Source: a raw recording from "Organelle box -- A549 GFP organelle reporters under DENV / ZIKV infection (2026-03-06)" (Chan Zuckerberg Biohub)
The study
Live human A549 lung adenocarcinoma cells, each well carrying one GFP-tagged organelle marker, were imaged in 3D every 6 h on a spinning-disk confocal in dengue-infected, Zika-infected and two uninfected wells. The collection allows organelles and cell appearance to be compared across conditions.

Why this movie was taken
It is one of 9 dengue fields (well C6) for the PEX3 marker; Zika (8 fields, well D6) and uninfected (17 fields, wells A6 and B6) share its layout, scale and contrast. Left: GFP-tagged PEX3, marking peroxisomes, as the archive's maximum projection, which may not span the cells' whole depth; reduced in size, gamma 0.7, brightest parts can saturate. Right: label-free phase, one plane, of the same field. No channel reports which cells are infected. Only 4 frames, at 0, 6, 12 and 18 h after the first frame; filming began a few hours after virus was added, exact delay and dose not given. 0.353 µm per pixel. Cells can move, divide or detach unseen between frames. No correction for bleaching, drift or focus. Fields of one well may overlap and are not independent replicates.

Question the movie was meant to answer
Do the amount, brightness or distribution of the peroxisome signal, or the number and shape of the cells, change over 18 h in the dengue-infected well, and does any change differ from Zika-infected and uninfected wells?

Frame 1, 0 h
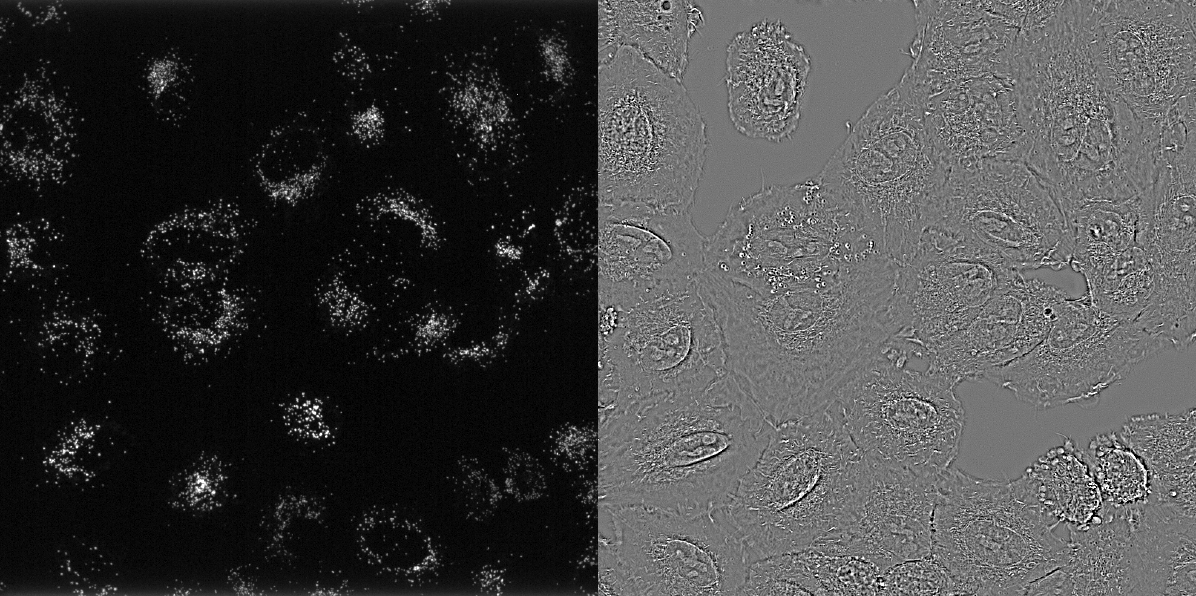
These A549 lung epithelial cells each carry a population of peroxisomes, which the PEX3 tag shows as dozens to well over a hundred separable puncta per cell. PEX3 sits in the peroxisomal membrane and docks PEX19, the carrier that delivers new membrane proteins. Peroxisomes shorten very-long-chain fatty acids, help make ether lipids and handle hydrogen peroxide. They also carry MAVS, which relays viral RNA detection to interferon responses. In other work, dengue and West Nile capsid proteins bound PEX19 and infected cells lost peroxisomes, although a Zika capsid unable to bind PEX19 still lowered peroxisome number in A549 cells [PMC8874546], so the mechanism is unsettled. This series asks whether a similar loss appears over 18 h.

For now, most cells look healthy: spread, adherent, with clear nuclei, in a nearly continuous sheet with a few open gaps. Their peroxisomes gather around the nucleus as rings, one-sided crescents or compact clusters, probably held there by microtubule-based transport. Abundance and brightness already differ between neighbours, and one cell has fewer but brighter puncta, perhaps because each organelle carries more tagged PEX3. Two rounded, blebbing cells lie side by side next to a gap, with dim, fine puncta; they could be a recently divided pair, or stressed, dying or loosely attached. One spread cell is packed with refractile granules, possibly lipid droplets or vacuoles. Virus was added hours ago, but nothing here identifies infected cells, so this variety is a starting point, not a dengue effect.

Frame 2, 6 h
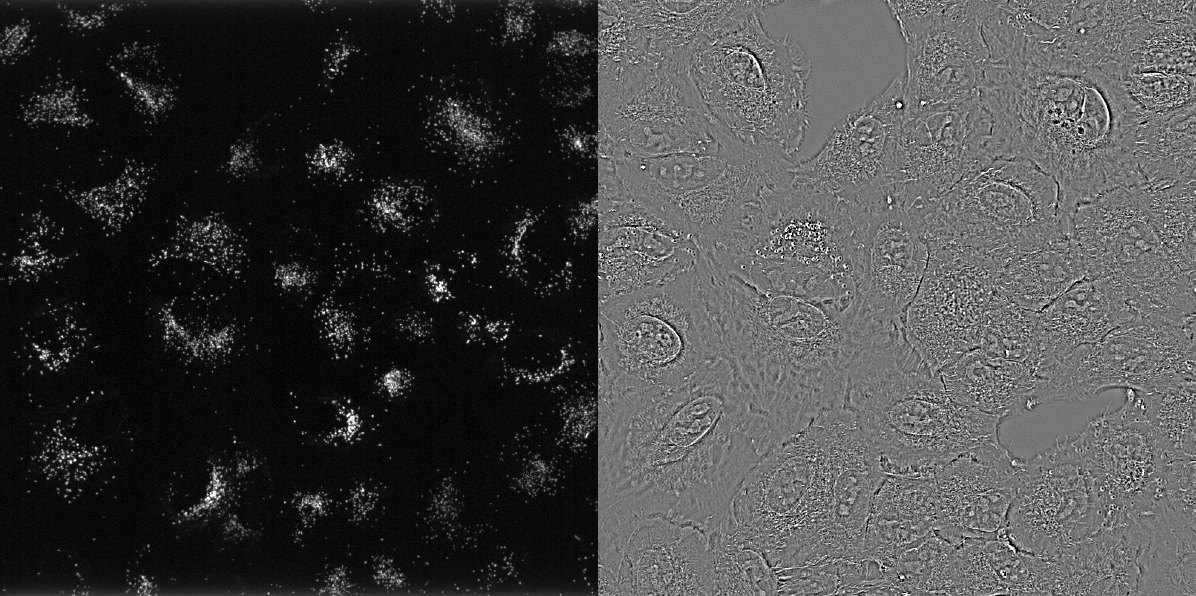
The sheet is growing and closing up: the lower gap has shrunk to about a quarter of its open area and the upper one to about half, while a third, small gap has closed. A spread cell now joins the margin of the upper gap, probably the one that stood alone inside it at 0 h, and more separate peroxisome clusters are visible. Division, migration and spreading could all contribute, but the 6 h interval hides which. Where the two rounded cells sat, two spread cells with fine, dim puncta now lie. If they are the same cells, they were re-spreading, perhaps after division, rather than dying.

Peroxisomes remain abundant, with no sheet-wide loss of PEX3 signal. They have been rearranged within cells: the cell with bright puncta, probably the same one, now holds them in a crescent beside its nucleus. In the granule-rich cell, the refractile granules have gathered from all around the nucleus into a cap on one side, and its peroxisomes have moved from a ring into the same cap; microtubule-based transport could draw both inward. Nothing here marks these changes as dengue-driven.

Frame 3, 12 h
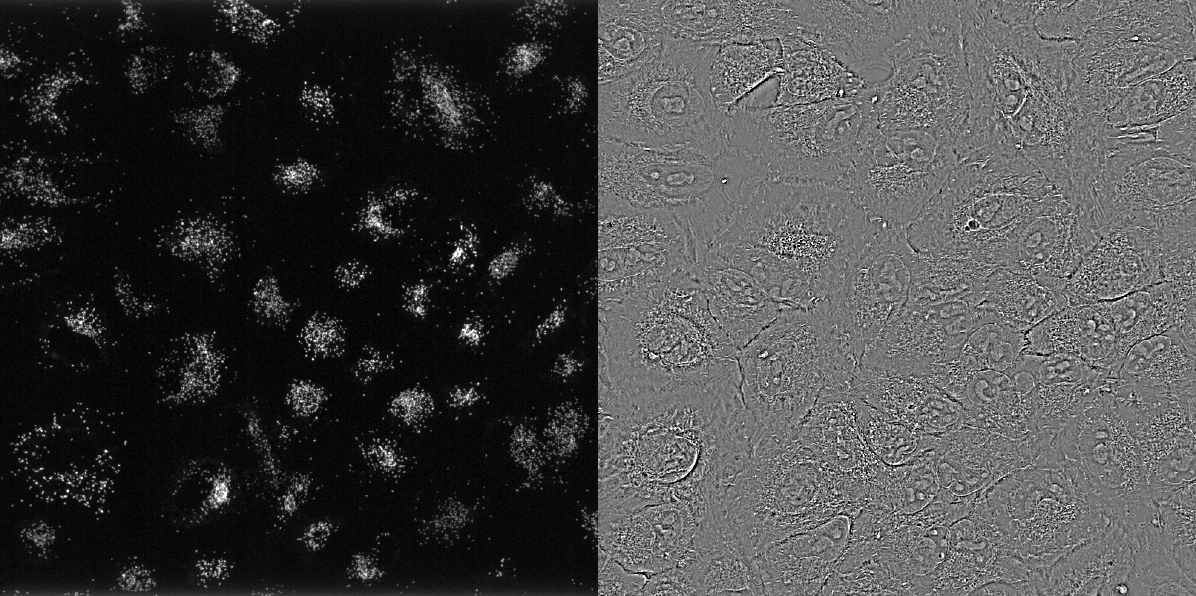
The epithelium has nearly sealed: cells have filled the lower gap, and only a small slit remains of the upper one. The two cells flanking that slit are thick and granular with dim peroxisomes, rather like the rounded pair at 0 h, so they may be recently divided daughters still spreading. More, smaller cells crowd the right and lower parts of the sheet, each with a compact peroxisome cluster. Division probably contributed, since daughters inherit a share of the mother's peroxisomes, but no mitosis was caught and migration could add to it.

Peroxisomes persist as abundant, separate puncta, with no general loss of PEX3 signal. They have drawn in: a typical cluster's radius is now about 5 µm, down from nearly 7 µm at 0 h. One large cell at the lower left is an exception, spreading sparse, bright puncta widely around a nucleus that has become large and round, perhaps ahead of division. Crowding, which leaves less cytoplasm to spread into, may explain part of the compaction, and altered transport is also possible. The granule-rich cell survives, its granules and peroxisomes packed more tightly on one side of its nucleus than at 6 h. Without an infection marker, none of this can be assigned to dengue.

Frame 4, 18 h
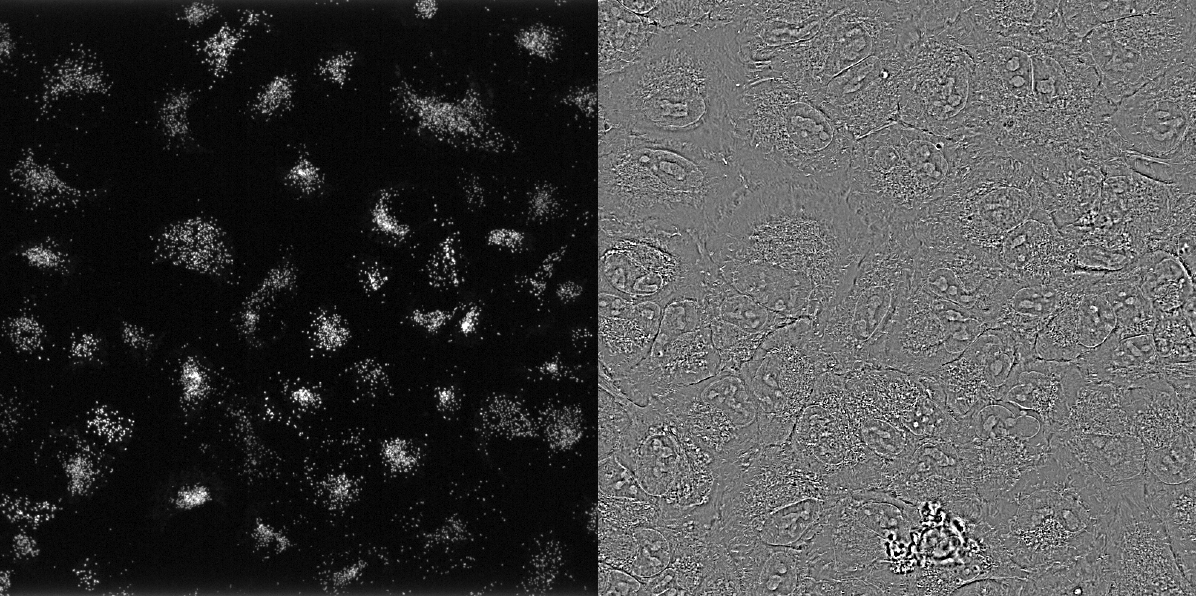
The sheet has now sealed: cells cover the last upper slit, and compact peroxisome clusters persist across the crowded layer. The lower-left cell with sparse puncta has been replaced by two smaller groups of similarly sparse, bright puncta. Together they hold about as much PEX3 signal as the single cell did, split roughly 60:40, so it may have divided and shared its peroxisomes, though no mitosis was caught. A cell with a finer, denser cluster now lies between them, so a neighbour moving in or one cell rearranging its peroxisomes cannot be excluded.

One cell near the lower edge is shrunken, highly refractile and blebbed, probably dying by apoptosis. No distinct PEX3 cluster coincides with its body. It may have lost its peroxisomes or lifted out of the projected depth. Dengue can kill cells, but so can crowding or ordinary turnover, and one death settles nothing.

The granule-rich cell's granules have lost most of their refractility, as if they had shrunk, been consumed or left the focal plane. Its peroxisomes have not dispersed with them: they still form a compact, even patch on one side of the nucleus, about as wide as at 12 h. Over 18 h the field's PEX3 signal rose by nearly half, in step with the number of peroxisome clusters, so signal per cluster held steady. Slow, partial or infected-cell-only loss remains possible.

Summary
Peroxisomes grow, divide and travel along microtubules, and PEX3 in their membranes recruits PEX19 carrying new membrane proteins. At 0 h, these A549 cells formed a gapped sheet, with peroxisomes in perinuclear rings, crescents and clusters that differed between neighbours. By 6 h, the two main gaps had shrunk to about a quarter and a half, and two rounded cells had probably re-spread. By 12 h only a small slit remained, smaller cells crowded the right and lower sheet, and by 18 h the sheet had sealed. Division, migration and spreading could all contribute, but no mitosis was caught. Typical peroxisome clusters tightened from about 7 to 5 µm in radius. One granule-rich cell drew its granules and peroxisomes to one side of its nucleus by 6 h and packed them tighter by 12 h; at 18 h the granules had faded but the peroxisomes stayed gathered. One cell near the lower edge was shrunken and blebbed at 18 h, probably dying. PEX3 puncta stayed abundant throughout.

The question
Partly. Total PEX3 signal rose by nearly half over 18 h while peroxisome clusters rose from about 32 to 47, so signal per cluster was unchanged. Clusters only approximate cells. One other dengue field, two Zika and two uninfected fields also showed no marked loss per cluster, and cluster number rose in all but the dengue one. Clusters tightened by about a third in both dengue fields, and less or not at all in the Zika and uninfected ones. The second dengue field tightened without gaining clusters, while still partly open, so crowding may not be the whole cause. This is only a lead: both fields share one well, the Zika fields began denser, and the size of the difference depends on how clusters are separated. Several blebbed cells appeared in one Zika field by 18 h, against one clear case here and none obvious in the uninfected pair. No infected cell is identified, so nothing can be assigned to dengue, and loss confined to infected cells could be hidden. In other work, Zika's peroxisome loss was measured at 48 h [PMC6678468], so this series may end too early.

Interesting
1. The lower-left cell kept sparse, bright peroxisomes from 0 to 12 h, and two similar groups, with about the same summed signal, lay there at 18 h. Daughters may inherit a mother's peroxisome pattern; in other mammalian cells, peroxisomes gather at the spindle poles and are shared equally [PMC2633614]. Confidence is modest, because tracking is broken and another cluster lies between the groups; imaging every 10 minutes with a DNA marker would test it.

2. The granule-rich cell's granules and peroxisomes gathered together, then the granules faded while the peroxisomes stayed. If the granules are lipid droplets, they may have been consumed beside the peroxisomes; in fasted fat cells, peroxisomes move to droplets and promote fat breakdown [PMC6989686]. I am fairly confident of the shared region and the fading, but unsure of the granules' identity or any contact; a lipid dye, high-resolution imaging and brief microtubule disruption would test this.

3. A large cell in the upper right kept a broad peroxisome patch and appears to have two nuclei at every time point. Peroxisome number may scale with cell size or DNA content. Confidence is low, because two overlapping cells could look the same; membrane and DNA labels with full-depth peroxisome counts would decide.

